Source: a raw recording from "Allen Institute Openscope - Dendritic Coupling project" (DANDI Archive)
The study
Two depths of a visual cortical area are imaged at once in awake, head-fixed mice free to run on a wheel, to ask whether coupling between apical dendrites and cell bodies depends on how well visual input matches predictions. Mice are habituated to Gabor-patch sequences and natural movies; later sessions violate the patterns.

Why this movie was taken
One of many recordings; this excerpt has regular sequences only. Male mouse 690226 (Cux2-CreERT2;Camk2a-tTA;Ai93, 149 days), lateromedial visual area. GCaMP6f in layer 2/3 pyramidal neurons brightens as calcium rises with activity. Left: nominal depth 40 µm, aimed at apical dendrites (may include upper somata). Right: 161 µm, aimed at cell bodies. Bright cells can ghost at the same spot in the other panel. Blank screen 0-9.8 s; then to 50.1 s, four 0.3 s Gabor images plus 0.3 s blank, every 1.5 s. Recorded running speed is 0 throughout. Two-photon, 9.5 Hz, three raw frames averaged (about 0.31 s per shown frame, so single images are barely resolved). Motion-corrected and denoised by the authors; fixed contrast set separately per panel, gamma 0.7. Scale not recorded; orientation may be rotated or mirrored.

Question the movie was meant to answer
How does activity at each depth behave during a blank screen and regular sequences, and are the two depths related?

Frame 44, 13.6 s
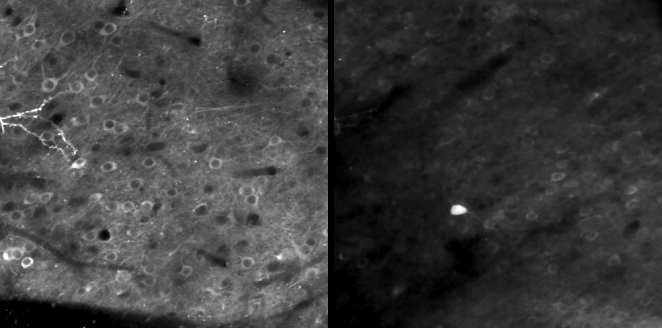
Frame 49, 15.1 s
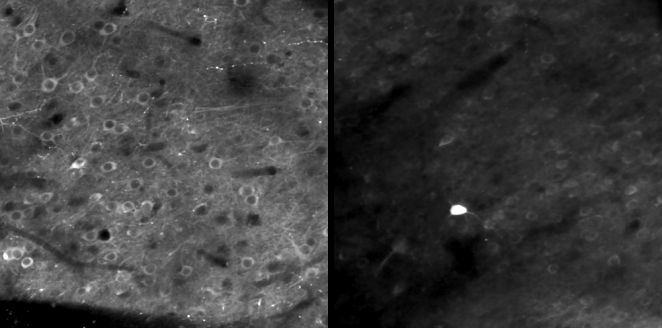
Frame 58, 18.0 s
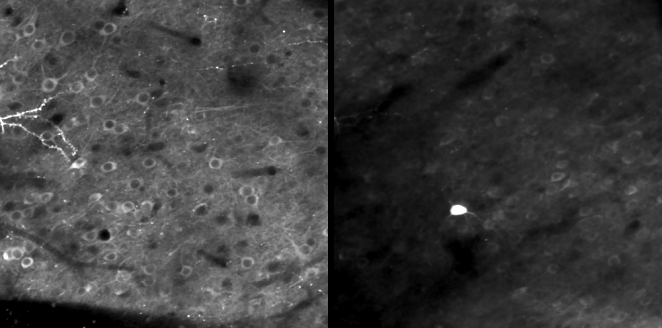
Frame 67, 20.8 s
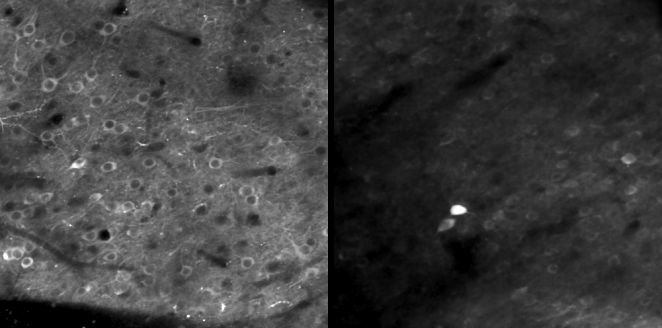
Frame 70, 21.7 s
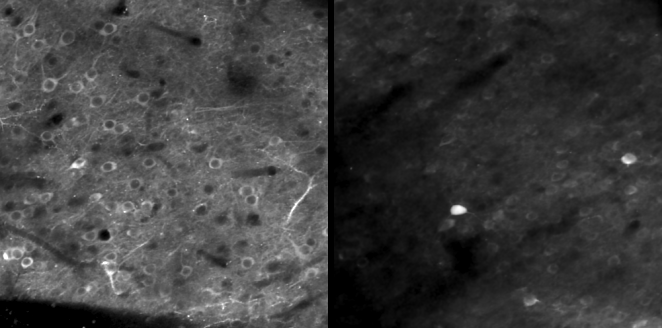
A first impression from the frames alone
One deep soma recurs with several of the branching dendrite's events. Seen in the frames: a deep ring soma at the same spot brightens near 13.6, 18.0 and 22.7 s, around the dendrite's first, second and fourth large events. It may also be slightly raised at 20.8 s, after the third. It is not obviously raised at 25.8 or 29.0 s, and I see no strong flare after the arbor goes quiet. The notes treated these as separate deep cells. Established: crosstalk copies signal at the same lateral spot, and these two lie far apart, so crosstalk cannot explain the match. Inference: two different neurons probably share an intermittent drive. A single neuron is unlikely because the arbor's trunk leaves the field on the far side. The soma may lag by about a frame at 22.7 s. With three to four matches picked by eye among many cells, chance remains a real alternative.

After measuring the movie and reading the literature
Distant cell body sometimes fires with shallow dendrite
In one 50-second clip of a mouse's visual cortex, one deeper nerve cell lit up within about a third of a second of four of seven calcium bursts in a shallow dendrite far across the image but ignored two strong bursts, so they are probably two different cells that are sometimes active together, although chance is not ruled out.

First the limits. This is one pair in one 50 s clip. The decisive tests, the full-session 9.5 Hz recording and the orientation of each Gabor sequence, could not be run. After correcting for the search, 6 of 12 combinations of event threshold and tolerance are not significant.

A spiny dendritic arbor entering the shallow field at one edge fires seven bursts between about 13 and 31 s and then almost stops. A ring-shaped soma in the deeper plane, far across the field, flares with several of them, and it is the same cell each time. Four of seven arbor onsets (frames 43, 55, 71, 98) have a soma onset within one displayed frame, about 0.3 s. The soma's 19.2 s event comes three frames before the arbor's small third peak. The fifth and sixth bursts, nearly as strong as the first two, raise the soma by only 25 and 95 raw units, against 584-2359 around the others. The soma does not lag; correlation peaks with it one frame ahead.

Is it chance? Among about 123 deep spots this soma matches best (r=0.63), and its own map over the shallow plane picks out this arbor. Inside the active window r is 0.47, search-corrected p=0.018; one-frame coincidence gives 0.036. Removing any single matched event leaves it ranked first to third of 113. But with a two-frame tolerance another deep spot does better, and p is 0.29-0.32 in three of four settings. Chance keeps about 30%.

Motion, panel-wide brightness and a fixed place in the stimulus cycle do not explain it. Crosstalk lands at the arbor's own position. Three-frame averaging and the authors' denoising blur timing, so order within a frame is not interpretable; they should not copy signal across the field (inference). The short excerpt is the main weakness: it shows one active episode. A bright neighbour makes the faint last match the least secure.

The two are very probably different neurons: opposite trunk exit, about two thirds of the field apart, two strong bursts skipped, one lone soma event. What links them is untested. A sister dataset redraws Gabor orientation every sequence, so shared tuning could suffice.

No opened movie tests the pair: this mouse's other two sessions contain the soma but the arbor is not active. One clean-looking far pair appears in rec_15985541; two in rec_15984170 look periodic and ghost-like.

The nearest paper opened, PMC8376248, already defines coactive layer 2/3 pairs against shifted surrogates. Only the dendrite-with-another-cell's-soma form is left as new, for one pair.

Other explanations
1. Chance among many cells in a shared active epoch: about 30%. For: one clip, four matches, corrected p not below 0.05 in 6 of 12 settings, another deep spot does better at two frames, the arbor was picked for being conspicuous, no usable repeat. Against: window r p=0.018, one-frame coincidence p 0.036, and the reverse map from the soma returns this arbor as its largest structure.
2. One neuron, arbor as the soma's dendrite: about 4%. For: dendrites can have local events. Against: missed strong events, opposite trunk exit, distance.
3. Arbor as the soma's axon: about 1%. Against: thick, spine-bearing branches and missed events.
4. Crosstalk: about 1%. The ghost is at the arbor's own spot in the deep panel (36,111; window r 0.76), not at the soma.
5. Movement, panel-wide brightness, denoising, three-frame averaging or light from a bright neighbour: about 4%. Motion at most 0.05 px; partial r 0.64. A neighbouring cell is bright at frames 93-94 and 100; at 93-94 the soma stays dark, and at 99-100 its own ring is visible, but that last, small match is the least secure.

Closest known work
Nearest: PMC8376248 (opened, passages). Layer 2/3 pyramidal neurons in awake mouse visual cortex, coactive pairs defined against circular-shift surrogates and grouped into ensembles. Same: pairwise co-activity above shifted surrogates. Differs: somata only, planes 5 µm apart, minutes of data. Left as new: only that one member is seen through a distant shallow dendrite, in one pair.
PMC5519560 (opened, passages): V1 layer 2/3 cell-to-cell noise correlations fall by only ~23% at 200 µm, so distant correlated cells are expected. Differs: V1, averages, no dendrites.
PMC10192216 (opened, passages): pairwise ROI correlations for dendrites and for somata, not across depths.
PMC10860604 (opened, passages): related stimulus and aim; no cross-depth pairs.
PMC6974354 (abstract only): tuft-soma coupling within single layer 5 neurons; here most likely two cells.

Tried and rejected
Soma lag after the dendrite: correlation peaks with the soma one frame ahead. A match at 20.8 s: no peak there. Different neighbouring cells giving the flares: same ring each time. Fixed position in the Gabor cycle: whole-cycle shifts lose most of the correlation. Panel-wide drive: partial r unchanged. A large correlated group: no other deep spot reached three one-frame coincidences at the main threshold; of shallow spots clear of the arbor only two, with three events each. Uniqueness: rejected. Of 33 bursty shallow spots, 8 had a far deep partner that no shift matched; four of these are pieces of this arbor with this soma, and the other four are other pairs, some possibly dominated by one shared event. The four 'hits' of a check in this movie are one pair counted four times. Raw r of at least 0.6 as evidence: 0.6% of far pairs reach it, 0.4% after shifting. Replication in this mouse: field re-found, arbor not active. The two hits in rec_15984170 as repeats: discounted as periodic and ghost-like. The a check script crashed on rec_15984748 (no eligible pairs); covered in a check.

